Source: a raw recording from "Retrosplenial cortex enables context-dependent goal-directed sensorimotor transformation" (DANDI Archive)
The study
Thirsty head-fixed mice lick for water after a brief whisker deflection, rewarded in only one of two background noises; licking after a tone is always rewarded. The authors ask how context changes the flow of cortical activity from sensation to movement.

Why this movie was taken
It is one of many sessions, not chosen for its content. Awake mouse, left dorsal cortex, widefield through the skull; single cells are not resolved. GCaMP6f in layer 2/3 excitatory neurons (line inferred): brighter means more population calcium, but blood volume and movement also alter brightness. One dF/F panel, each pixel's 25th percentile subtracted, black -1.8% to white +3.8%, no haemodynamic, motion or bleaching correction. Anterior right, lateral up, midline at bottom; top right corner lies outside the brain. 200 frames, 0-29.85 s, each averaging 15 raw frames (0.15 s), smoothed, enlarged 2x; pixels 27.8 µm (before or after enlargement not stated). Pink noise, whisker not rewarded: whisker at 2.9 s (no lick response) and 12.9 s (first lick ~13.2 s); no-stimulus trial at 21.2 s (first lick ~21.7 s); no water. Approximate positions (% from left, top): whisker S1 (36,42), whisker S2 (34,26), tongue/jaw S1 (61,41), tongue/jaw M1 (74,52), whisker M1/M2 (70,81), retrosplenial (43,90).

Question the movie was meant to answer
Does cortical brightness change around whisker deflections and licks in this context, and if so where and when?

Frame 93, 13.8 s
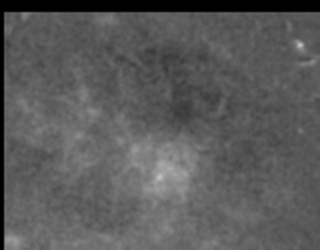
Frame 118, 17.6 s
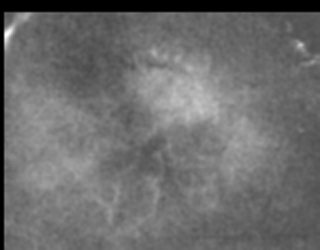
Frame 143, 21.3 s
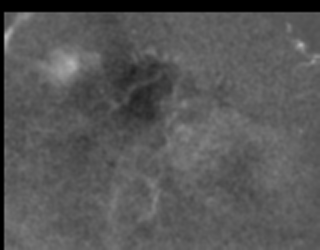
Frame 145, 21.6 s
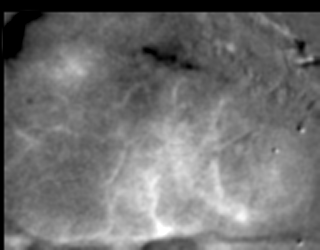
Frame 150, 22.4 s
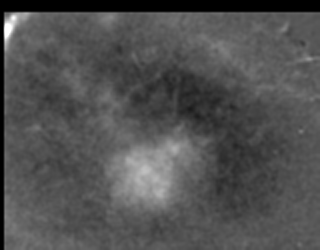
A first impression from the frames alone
Orofacial cortex dips, rather than lights up, about half a second after both listed licks. Frames: around the licks at about 13.2 and 21.7 s the rise is strongest medially and in limb/trunk cortex, and tongue/jaw M1 shows no distinct focus. Within about 0.6 s, cortex around and lateral to tongue/jaw S1 falls below its surroundings (13.8 s). At 22.4 s a dark arc wraps the still-active limb/trunk patch. At 22.2-22.4 s thin vessel branches inside the arc stay slightly bright, so filling of surface vessels is not evident. Knowledge: licking normally engages tongue/jaw areas, and the GFP comparison in the notes brightened there around a rewarded lick, the opposite sign. Inference: a lick that meets no water may be followed by suppression or early termination of orofacial activity. Capillary-level blood filling after the broad burst is the main alternative.

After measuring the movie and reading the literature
Mouth-area cortex dims after licks, cause unproven
After both listed licks in this movie, and all 6 licks in three movies of two calcium-reporting mice, the tongue/jaw sensory area of cortex dimmed whether or not water came, but blood-volume change was not measured and a similar dim arc appears in a mouse whose marker cannot report calcium.

The decisive test, separating blood from calcium over many lick-aligned trials, cannot be run on these movies. What is seen is a brightness dip; its cause is untested.

In this movie tongue/jaw S1 falls to -0.6% after the first lick and -0.9% after the second. The title overstates this. At the first lick S1 and M1 both brighten to 1.9% in a brain-wide burst, M1 then returns only to about zero, and the dark zone moves into limb cortex. Before the second lick S1 had already dropped from 1.98% to 0.39%. The arc at 22.2-22.35 s is clean and unclipped, but movement spoils frames from 22.65 s. A similar arc at 18.9-19.2 s has no listed lick. Within this clip lick-locking is marginal (p 0.03 to 0.18).

Pooling strengthens the dip but not the interpretation. In three GCaMP movies from two mice, S1 fell below -0.5% within 2.85 s of 6 of 6 licks, against 2.5 expected (p = 0.012). Within 1.2 s the count was 4 of 6 (p = 0.045). Windows were chosen afterwards. Two of two rewarded licks dipped, as did four of four unrewarded, so missing water is not needed; four licks in one mouse carry the reward comparison. The arc itself did not recur after the other five licks.

The GFP mouse, which cannot report calcium, dipped after its one lick, but late and without the arc. At other times it showed an arc-like pattern as often as this movie did (6.6% against 6.1% of windows) and equal S1 variability. Blood or movement can therefore produce such a picture, though this does not show that they did here. Against blood, the dips come early (0.6-0.9 s) and surface vessels darken little. Against my own first idea, broad bursts in general were not followed by arc troughs above chance: 29 of 45 against 30.8 expected.

I favour an ordinary reward-independent undershoot after lick-related movement, mixing indicator decay, falling activity and blood (about 60%). A real calcium fall (22%) and coincidence (12%) remain open. Averaging could not create the dip; percentile subtraction only shifts zero; a two-lick excerpt can exaggerate a rule.

The source paper, as far as read, describes no post-lick dip; its figures could not be seen. Nearest known: orofacial suppression before a withheld lick (PMC8285666) and haemodynamic negative contrast in uncorrected GCaMP images (PMC5003860). Only an early post-lick dip, not shown to be calcium, is left as possibly new.

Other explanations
(1) Real, reward-independent fall of layer 2/3 calcium after licking (end of licking, surround inhibition), about 22%. For: 6 of 6 GCaMP licks, early timing, weak vessel darkening, no arc after the single GFP lick. Against: the arc pattern and equal amplitude occur in GFP; no blood correction; GFP also dips once after its lick.

(2) Coincidence with ongoing fluctuation, about 12%. For: this movie alone gives p 0.03-0.175; similar arc at 18.9-19.2 s; S1 decline before the second lick; 42% of random windows in this movie contain such a dip. Against: pooled 6 of 6, p = 0.012, though post hoc.

(3) Suppression caused by missing water, about 3%. Against: 2 of 2 rewarded RD045 licks dip (-1.19, -1.73) alongside 2 of 2 unrewarded (-1.13, -2.7). Four licks in one mouse are not a formal reward test, and lick counts are unlisted.

(4) Motion or display artefact, about 3% for 13.8 and 22.2-22.35 s: low motion index, no clipping.

Processing: 15-frame averaging and 0.8 px smoothing can blur but not create a 0.6-1% regional dip. Subtracting each pixel's 25th percentile sets where zero lies, so 'below baseline' is relative; the drop from pre-lick level does not depend on it. The excerpt (two licks) can make a chance coincidence look like a rule. Widefield imaging cannot assign depth or separate blood from calcium.

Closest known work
PMC8285666 (opened in passages), nearest biology. Same: transient tjS1/tjM1 decrease in widefield calcium in licking mice, same laboratory, supported by spikes and with tdTomato controls. Differs: follows the whisker stimulus, BEFORE a delayed lick, and helps withhold it.

PMC5003860 (opened in passages), nearest technical result. Same: uncorrected widefield GCaMP map dominated by negative haemodynamic contrast after activation. Differs: 1.7 s after tactile whisker stimulus onset, 38-trial average, measured reflectance.

PMC13313688 (opened in passages): source; no post-lick dip in the text read.

PMC6859494 (not opened; abstract only): tjM1 activity encodes licking direction.

Left as new at most: an early, reward-independent post-lick dip in tongue/jaw S1, not shown to be calcium.

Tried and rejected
- Burst-triggered rule (my own earlier claim): 29/45 bursts against 30.8 expected at prominence 0.5, 19/28 against 19.3 at 0.8, 9/13 against 8.2 at 1.2; withdrawn.
- Stable arc after the first lick: it migrates into the limb patch (r = -0.19).
- 'Rather than lights up': false for the first lick.
- Lick-locking within this clip: p 0.03-0.175, best only for the global-subtracted arc.
- Arc template in other movies after licks: 0 of 5 above r 0.6.
- Surface-vessel filling as sole cause: weak at both dips.
- GFP as opposite-sign evidence: at tjS1 no rise within 0.45 s (0.24 before, 0.06 peak), later fall.
- Motion and clipping: not the cause at 13.8 or 22.2-22.35 s; 22.65-23.55 s rejected.
- Tests not possible: haemodynamic correction, many-trial lick alignment, lick number.
- 7 searches found no post-lick report, not proof of absence.

